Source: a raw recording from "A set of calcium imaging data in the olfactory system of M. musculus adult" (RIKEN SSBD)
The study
Two-photon GCaMP imaging in living adult mice of olfactory sensory neurons and of mitral/tufted cell dendrites in bulb glomeruli, under controlled nasal airflow. Series vary airflow, odor, dilution, and periodic versus continuous flow. Each movie is one trial.

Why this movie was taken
It is one trial of a concentration series in a tracheotomized mouse, using a mixture containing acetophenone at 1:2700. Odor and dilution are inferred from the file label; the file name suggests guaiacol as the other component, but proportions are unknown. GCaMP3 reports calcium in mitral/tufted dendrites (cell type inferred). Artificial sniffing has one cycle per 0.6 s (inferred). Both panels show the same 509 x 24 µm strip, 0.66 µm per pixel. Top: fluorescence (gray). Bottom: dF/F against the 48-53 s mean: black no change, red +30%, yellow +80%, white +150% or more, blue -25%, cyan -50%. 207 frames, 0.106 s apart, each averaging 3 scans, cover 48.0-69.8 s of a 73 s recording. Odor onset is not recorded; about 55 s is inferred from signals in sampled trials. The bottom panel is blurred, strong responses can clip, and motion and bleaching are uncorrected.

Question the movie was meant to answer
Does calcium change along this strip around odor presentation and, if so, where, when, in which direction, and with what relation to the sniff cycle?

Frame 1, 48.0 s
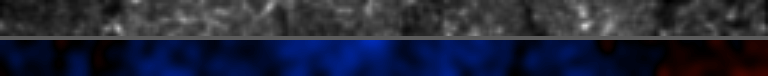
The strip crosses the glomerular layer of the olfactory bulb, where axons of sensory neurons sharing one odorant receptor converge and release glutamate onto mitral and tufted cell dendrites. Calcium enters these dendrites through glutamate receptors and voltage-gated channels as the cells depolarize and fire, and GCaMP3 reports it with a lag of some tenths of a second. Periglomerular and short-axon cells can suppress the same dendrites, so an odor may lower calcium in one glomerulus while raising it in another. Because the mouse is tracheotomized, artificial sniffs, about one per 0.6 s, set nasal airflow independently of breathing. The trial asks which tufts respond to the diluted acetophenone mixture, and whether they follow each sniff.

The network is now at rest, before the inferred odor onset. Textured, dendrite-rich patches separated by darker gaps are probably glomerular tufts and the spaces between them. Calcium signal in most of the strip, most clearly its middle, sits modestly below the pre-odor mean, while the tissue at one end sits slightly above it. These tufts may be at different points of an airflow-driven or spontaneous rhythm; one frame cannot separate that from noise or slight tissue movement.

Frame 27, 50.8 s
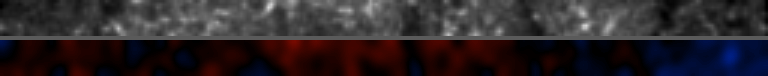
The resting tufts are already rhythmically active before odor, and the rhythm is that of the sniff. Calcium in the middle patch peaks near 48.2, 48.9, 49.5, 50.0 and 50.7 s and falls to as much as about 10% below the pre-odor mean between peaks, one swing per 0.6 s. The other patches cycle at the same rate, more weakly at the leading-signal-poor end opposite the far end and in the patch next to the far end. Tissue at the far end peaks about 0.15-0.2 s before the middle, at 48.1, 48.7, 49.3, 49.9 and 50.4 s, so it is often already falling when the middle is high, as at 50.8 s.

This confirms the rhythm reading of the first frame and gives each patch its own place in the cycle. The dendritic texture stays in place, so sideways drift is unlikely; small depth movements remain possible, but would not readily give each patch its own timing. In other work, respiration-locked bulb activity comes mainly from sensory neurons that respond to air pressure (PMC8007577). Mechanically evoked input, with inhibition shaping each glomerulus's timing, therefore probably drives this.

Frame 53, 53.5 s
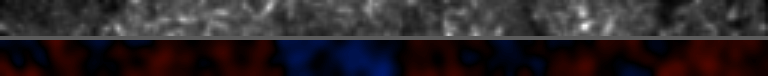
The tufts keep cycling at rest, and no odor response has appeared. The middle patch peaks near 51.3, 51.8-51.9, 52.4 and 53.1 s, one rise per 0.6 s sniff, and the far end near 51.1, 51.7, 52.3, 52.9 and 53.5 s. The far end therefore runs about 0.16 s ahead of the middle in every cycle, and the patches between lie close to the middle or slightly ahead of it. The middle patch changes as a unit, bounded by darker gaps, as expected if one glomerulus's dendrites share the same sensory input. The fixed offsets between patches probably reflect differences in airflow-evoked input timing and local inhibition.

At 52.1 s nearly the whole strip is low at once. Similar shared lows fall near 51.5 and 52.8 s, about one sniff before and after, because the far end is still low when the other patches reach their troughs. The dip therefore belongs to the sniff cycle, and needs neither a tissue shift nor a separate burst of inhibition.

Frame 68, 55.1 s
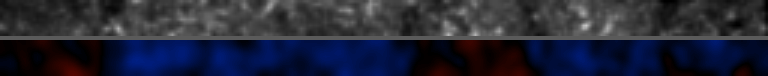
The tufts are still following airflow, and no clear odor response has emerged by the inferred onset. Calcium in the middle patch peaks near 53.6, 54.2 and 54.9 s and is low near 54.0, 54.6 and 55.1 s, one swing per artificial sniff. Calcium therefore rises and decays within each sniff, probably because airflow-evoked sensory input arrives as a brief volley.

Coordination between patches stays fixed: the far end peaks near 53.5, 54.1 and 54.7 s, keeping its lead of about 0.16 s, so the strip-wide lows at 54.6 and 55.1 s are again shared troughs of one rhythm. The patch between the middle and the far group departs from it at the end. At the same point of the two previous sniffs its calcium was about 10% below the pre-odor mean, but at 55.1 s it is slightly above. Late decay of the last volley could explain this, or input has begun to reach this glomerulus early. One frame cannot decide.

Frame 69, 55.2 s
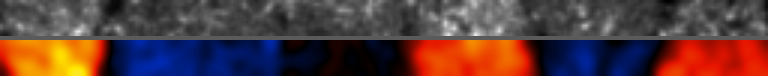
The odor response has begun. Three separate groups of tufts, one at each end of the strip and one beside the middle patch, all gain calcium within a single 0.1 s frame. The end opposite the far end rises most, to about 60% above the pre-odor mean and more in its brightest dendrites, the patch beside the middle to about 40%, and the far end to about 30%, well beyond the resting swings of under 15%. The dark gaps bound these rises and the tissue between stays low or near baseline, so a depth shift is unlikely.

Sensory neurons whose receptors bind the mixture have probably fired a synchronized volley as a sniff carried odor to the epithelium, driving mitral/tufted dendrites in their own glomeruli. The dips elsewhere were already present at 55.1 s, so they are not yet evidence of odor-evoked inhibition. The missed trough beside the middle at 55.1 s was probably the start of this response, since that patch now rises steeply.

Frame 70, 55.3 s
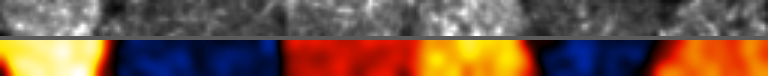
The responding tufts are still loading with calcium, and the middle patch has now joined them. The end that led the response climbs from about 60% to nearly 120% above the pre-odor mean. The patch beside the middle goes from about 40% to 70%, and the far end from about 30% to nearly 50%, so all three are still gaining. Continued sensory input and firing probably drive these rises, with GCaMP3's slow binding smoothing them. The different slopes may reflect receptor affinity for the mixture or local inhibition.

The middle patch goes from baseline to about 25% as a unit, one frame after the others. It may be a weaker or later-driven glomerulus. Its usual sniff-locked rise is due about now, but that reaches only about 10%, so odor probably adds to it.

The two low-calcium regions stay about 8% below baseline and do not deepen, even beside strongly active neighbors. At this point of the sniff both would normally be rising, so they may be losing drive, but one frame does not establish odor-evoked suppression. The excitation remains glomerulus-specific.

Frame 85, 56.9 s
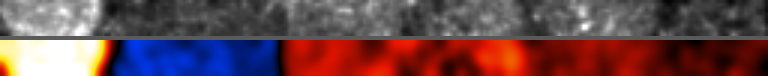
The first odor-evoked volley has given way to different response courses in each glomerulus. Calcium in the leading end reaches the display ceiling by 55.4-55.6 s and largely stays there, so its peak is hidden. The patch beside the middle peaks near 100% at 55.6-55.8 s, then falls to about 25% by 56.9 s. The far end peaks near 75% at 55.6-55.8 s and is down to about 10% by 56.9 s. Receptor adaptation, transmitter depletion or periglomerular inhibition could end these responses. The middle patch instead answers every sniff, peaking at about 40% at 55.4 s, 55% at 55.9 s and 50% at 56.5 s with troughs near 25%, far above its resting swings, so it too probably receives odor drive.

The two low regions now diverge. The one beside the far end rises slightly at 56.1 s, sags, then reaches nearly 30% at 56.7 s, suggesting late, sniff-paced excitation. The one beside the leading end sinks to troughs of about -16% over nearly three sniffs, yet still rises a little with each one. Its rhythm is about halved and held below rest, which fits odor-evoked inhibition or a reduced airflow-driven input.

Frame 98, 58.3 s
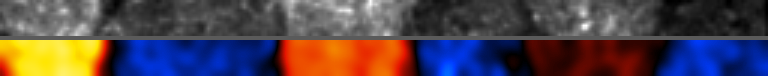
Sniff-paced excitation now carries on in two glomeruli, while two that fired early fall silent and drop below rest. The middle patch's dendrites swing between about 20% and 45-50% above the pre-odor mean, peaking near 57.1, 57.7 and 58.3 s, once per sniff. The patch beside the far end follows about 0.2 s later, peaking near 35% at 57.3 s and lower at 57.9 s. Before odor this patch peaked slightly ahead of the middle. Odor has therefore moved the middle about 0.1 s earlier in the sniff cycle and the other about 0.15 s later, probably through different receptor binding speeds, odor arrival or early inhibition.

The patch between them and the far end lose their remaining excitation by 57.5 s, settle near -15%, and stop following the sniff. Because neighbors keep following it, a general loss of airflow, bleaching or a depth shift cannot easily explain this. Delayed inhibition by periglomerular or short-axon cells, or adaptation of their own sensory input, is more likely.

The leading tuft falls from its ceiling to about 85%, with small rebounds at each sniff, consistent with waning but still sniff-paced drive. The region beside it stays suppressed, with its small rhythm intact.

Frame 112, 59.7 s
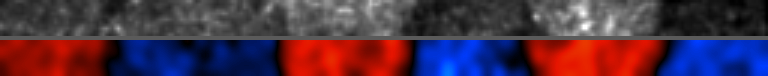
The leading tuft keeps losing its excitation, while the two sniff-following glomeruli keep going. Its calcium falls from about 85% above the pre-odor mean to about 20%, stepping down with small rebounds near 58.9 and 59.4-59.5 s. Neighboring dendrites shed much of their calcium within a single sniff, so indicator clearance alone should not take this long. Each volley is probably weaker than the last, through receptor adaptation, presynaptic inhibition or falling odor in the airway. Odor offset is not recorded.

The middle patch peaks near 58.3, 58.9 and 59.5 s, and the patch beside the far end near 58.6, 59.1 and 59.75 s. The lag of about 0.2 s in a 0.6 s sniff therefore persists, probably set by input timing and local inhibition. The second patch swings between about 15% and 35%, nearly as widely as the middle patch at about 20-45%, so it no longer looks clearly weaker.

The patch between them and the far end sink slightly to nearly -20%, without sniff-following. The region beside the leading tuft eases toward about -6% at each sniff and falls back to about -16%, so its drive is reduced rather than lost.

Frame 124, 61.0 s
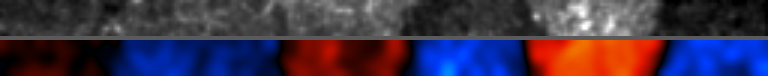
The leading tuft has almost finished its odor response, falling to within about 5% of its pre-odor mean by 61.0 s. Small upswings near 60.1 and 60.7 s ride on that decline, so sniff-paced input probably persists as the sustained drive wanes.

The middle patch peaks at nearly the same times. The patch beside the far end peaks near 60.4 and 60.9-61.0 s, keeping its lag of about 0.2 s. It now reaches just over 40%, rivaling the middle patch, so its recruitment is still building, perhaps through slower input or easing inhibition.

The region beside the leading tuft eases to about -6% at 60.2 s and -3% at 60.8 s, and falls back to about -14% between, the same once-per-sniff swing as before. Airflow-driven input therefore still reaches it while its calcium is held below rest.

The patch between the two sniff-followers and the far end instead stay nearly flat near -20%, having lost their resting swings. Sensory-terminal inhibition or receptor adaptation could remove their airflow-driven input; direct dendritic inhibition could also hold them silent.

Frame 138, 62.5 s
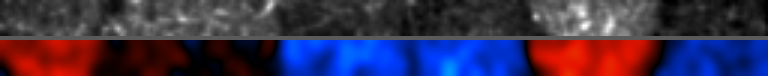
The middle glomerulus has stopped following sniffs. Its dendritic calcium falls from about 15% above the pre-odor mean at 61.0 s to about -13% by 61.5 s, when its next peak was due, and reaches about -24% by 62.5 s. In two sister trials, one more dilute and one with the guaiacol mixture, the same glomerulus also stops at 61.3-61.4 s, about 6 s after it began. A common event, most simply the end of the odor pulse, probably ends its drive and leaves its sensory neurons adapted or its dendrites inhibited below rest.

The patch beside the far end keeps cycling, peaking near 50% at 61.5 s and 55% at 62.1 s, so airflow continues; lingering odor in the mucus or slow sensory neurons could sustain it.

The region beside the leading tuft is released. Its calcium peaks at about 5% at 62.0 s and 8% at 62.6 s, above rest for the first time since odor began. Release of inhibition from the leading tuft is a poor explanation, because in the guaiacol trial that tuft is silent by 58.7 s while this region stays suppressed until about 62.5 s. The leading tuft itself, slightly below baseline at 62.3 s, jumps to about 20% by 62.5 s; renewed sniff-driven input or rebound could explain this.

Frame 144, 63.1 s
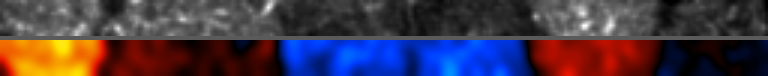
The leading tuft is being driven again, sniff by sniff and harder each time. Its calcium decays from about 20% above the pre-odor mean at 62.5-62.6 s to about 10% at 62.9 s, then climbs to nearly 60% by 63.1 s, one sniff after the previous rise. That timing favors renewed sniff-driven volleys over a single rebound. Sensory terminals may be recovering from adaptation or presynaptic inhibition, or the odor supply may have changed.

The region beside it dips to about -5% and returns to about 8% by 63.1 s alongside the leading tuft. It kept a small sniff rhythm all through its suppression, and that rhythm now has its full resting size and is centered near baseline, so the restraint on its input has lifted. The far end also rises from about -20% at 62.3 s to near baseline at 63.0-63.1 s, in steps at each sniff, its silence easing.

The middle glomerulus and its silent neighbor stay flat near -24%, while the patch beside the far end peaks near 45% at 62.7 s and falls to about 20%. Recovery is therefore glomerulus-specific.

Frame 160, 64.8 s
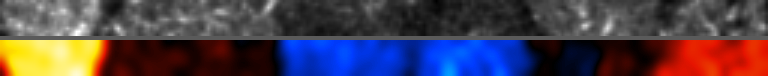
The two glomeruli at the ends of the strip, both early odor responders, are being re-excited with each sniff. Calcium in the far end peaks near 0% at 63.1 s, 15% at 63.7 s, 25% at 64.3 s and 30% at 64.8 s, its troughs rising from about -10% to slightly above baseline. The leading tuft rises in step, with peaks near 60%, 87% and 105% and a climb back to about 100% at 64.8 s, falling to about 33%, 51% and 67% between. Each sniff thus delivers a separate volley on top of a rising floor.

The patch beside the far end wanes from about 25% to near baseline, its shrinking peaks trailing the ends by one to two frames. One guess is that odor is thinning in the nose: late drive fades while strongly adapted or depolarization-blocked sensory neurons fire again. Circuit disinhibition could also contribute. The middle glomerulus stays low, with a first small upswing to about -17% at 64.4 s, and its neighbor is flat near -25%, so recovery is not general.

The region beside the leading tuft swings between about -5% and 15% with each sniff, rising together with that tuft rather than against it, which makes direct lateral inhibition between them unlikely.

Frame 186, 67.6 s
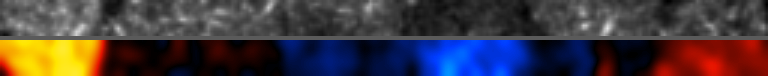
The middle glomerulus is emerging from its silence and following sniffs again. Its dendritic calcium peaks near 65.0, 65.6, 66.2, 66.8 and 67.5 s, once per sniff, with crests rising from about -9% to -2% and troughs from about -23% to -16%. It trails the far end by about 0.13 s, close to its resting offset, so the odor-period advance in its timing has gone. Airflow-driven input is probably reaching it again as inhibition or sensory adaptation eases. Its neighbor stays flat near -25% despite falling silent about 4 s earlier, so recovery is not simply set by time since silencing.

The leading tuft no longer builds. Its peaks reach nearly 120% at 65.6 s and then slip to just over 100%, with troughs near 70%, so the sniff-paced drive persists but has begun to wane. The region beside it swings with it between about 0 and 15-20%, which favors shared input timing over suppression between them. The far end still builds: its peaks grow from about 30% to 47% and its troughs from below 10% to nearly 20%. The patch beside it slips slightly below baseline, its late response essentially over.

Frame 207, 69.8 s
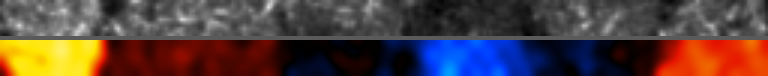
The glomeruli end the movie in different states, with the re-excited ends and the middle glomerulus all locked to the sniff. Calcium in the leading tuft swings by about 40% each sniff, its peaks sinking from about 100% at 67.9 s to 85% at 69.7 s and its troughs to below 50%, so its drive is slowly fading. The far end swings between about 15-20% and 45-48% with little decline, and the region beside the leading tuft between about -4% and 14%. Shared, sniff-timed sensory volleys probably drive all three.

The middle glomerulus rises and falls once per sniff between about -15% and near baseline, with swings approaching their resting size. Its peaks follow those of the far end by about 0.1 s, close to the offset it had before odor. Airflow-driven input has therefore probably returned with its resting timing.

Its neighbor stays flat near -25%, more than 12 s after falling silent, and shows almost none of its resting sniff swing. Because surrounding tufts cycle, general bleaching or loss of airflow is an unlikely cause; lasting adaptation of its sensory input or sustained inhibition remain possible. In anesthetized mice, reduced responses after prolonged odor largely reflected weaker sensory input (PMC4585128). Whether the odor is still present is unknown.

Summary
Each glomerulus pools sensory axons carrying one odorant receptor onto mitral/tufted dendrites, while local inhibitory cells shape their output. GCaMP3 shows all six patches of dendrites already cycling before odor (48-55.1 s), once per 0.6 s artificial sniff, each at its own phase; the far end leads the middle by about 0.16 s. At 55.2 s, three separate glomeruli gained calcium within one frame: both ends of the strip and the middle's neighbor. The middle followed at 55.3 s, and the patch beside the far end was recruited by about 56.7 s. The region beside the leading end was instead held below rest, with its sniff rhythm about halved.

The responses then diverged. The neighbor and far end lost their excitation by 57.5 s and sank to about -20%, without sniff-following. The middle followed every sniff until about 61 s, then fell silent. The patch beside the far end kept cycling until about 64 s, lagging the middle by about 0.2 s. The leading end decayed by 61-62.3 s, the suppressed region was released at about 62 s, and both ends were re-excited from about 62.5-63 s to the end. The middle regained its sniff rhythm from about 65 s, while its neighbor stayed near -25%. Adaptation and local inhibition probably both contribute.

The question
The movie answers this largely. Calcium clearly changes around the inferred onset: the 55.2 s frame shows abrupt rises bounded by dark gaps, well beyond the resting swings. Direction depends on glomerulus and time. At 58.3 s the leading and middle glomeruli are raised while the neighbor and far end are low; by 63.1 s the middle is low, and by 69.8 s the far end is strongly raised. Sniff-locking is present everywhere before odor. It persists in the middle until 61 s, in the patch beside the far end and in the suppressed region, vanishes in the neighbor, and returns in the ends and middle late on. A more dilute trial repeats nearly the same sequence, and a guaiacol-mixture trial shares the middle's 6 s response and the neighbor's lasting silence, so this is not one trial's accident. Without recorded odor timing or a blank, the odor's role in each change is not proved, nor is inhibition separated from lost input. Clipping hides the leading peak.

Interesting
1. The middle falls silent at 61.3 s, at nearly the same time in both sister trials, and both ends are re-excited within about 2 s. The odor pulse probably lasts about 6 s, and falling concentration may release saturated or adapted sensory neurons, or the circuit may disinhibit. The events are clear; the cause is a guess. Record odor with a photoionization detector, vary its duration, and image sensory terminals.

2. The neighbor is among the first to respond, then stays near -25% for over 12 s, its sniff swing cut from about 8% to almost nothing. It may have lost its resting airflow drive through sensory adaptation, or be held down by inhibition. I am confident of the silence, less so of its cause. Compare terminal and dendrite calcium, block GABA receptors, and run blank trials.

3. Odor shifts sniff timing in opposite directions. The middle moves about 0.12 s earlier in the cycle and the patch beside the far end about 0.17 s later, so a patch that slightly led at rest comes to lag by 0.2 s. The middle's timing returns after odor, and both sister trials show the same shifts. Sniff phase could carry odor information, through receptor affinity, airway position or inhibition. I am fairly sure of the shifts, though each spans only one to two frames. Test with faster scanning, single components, other dilutions and altered sniff rates.

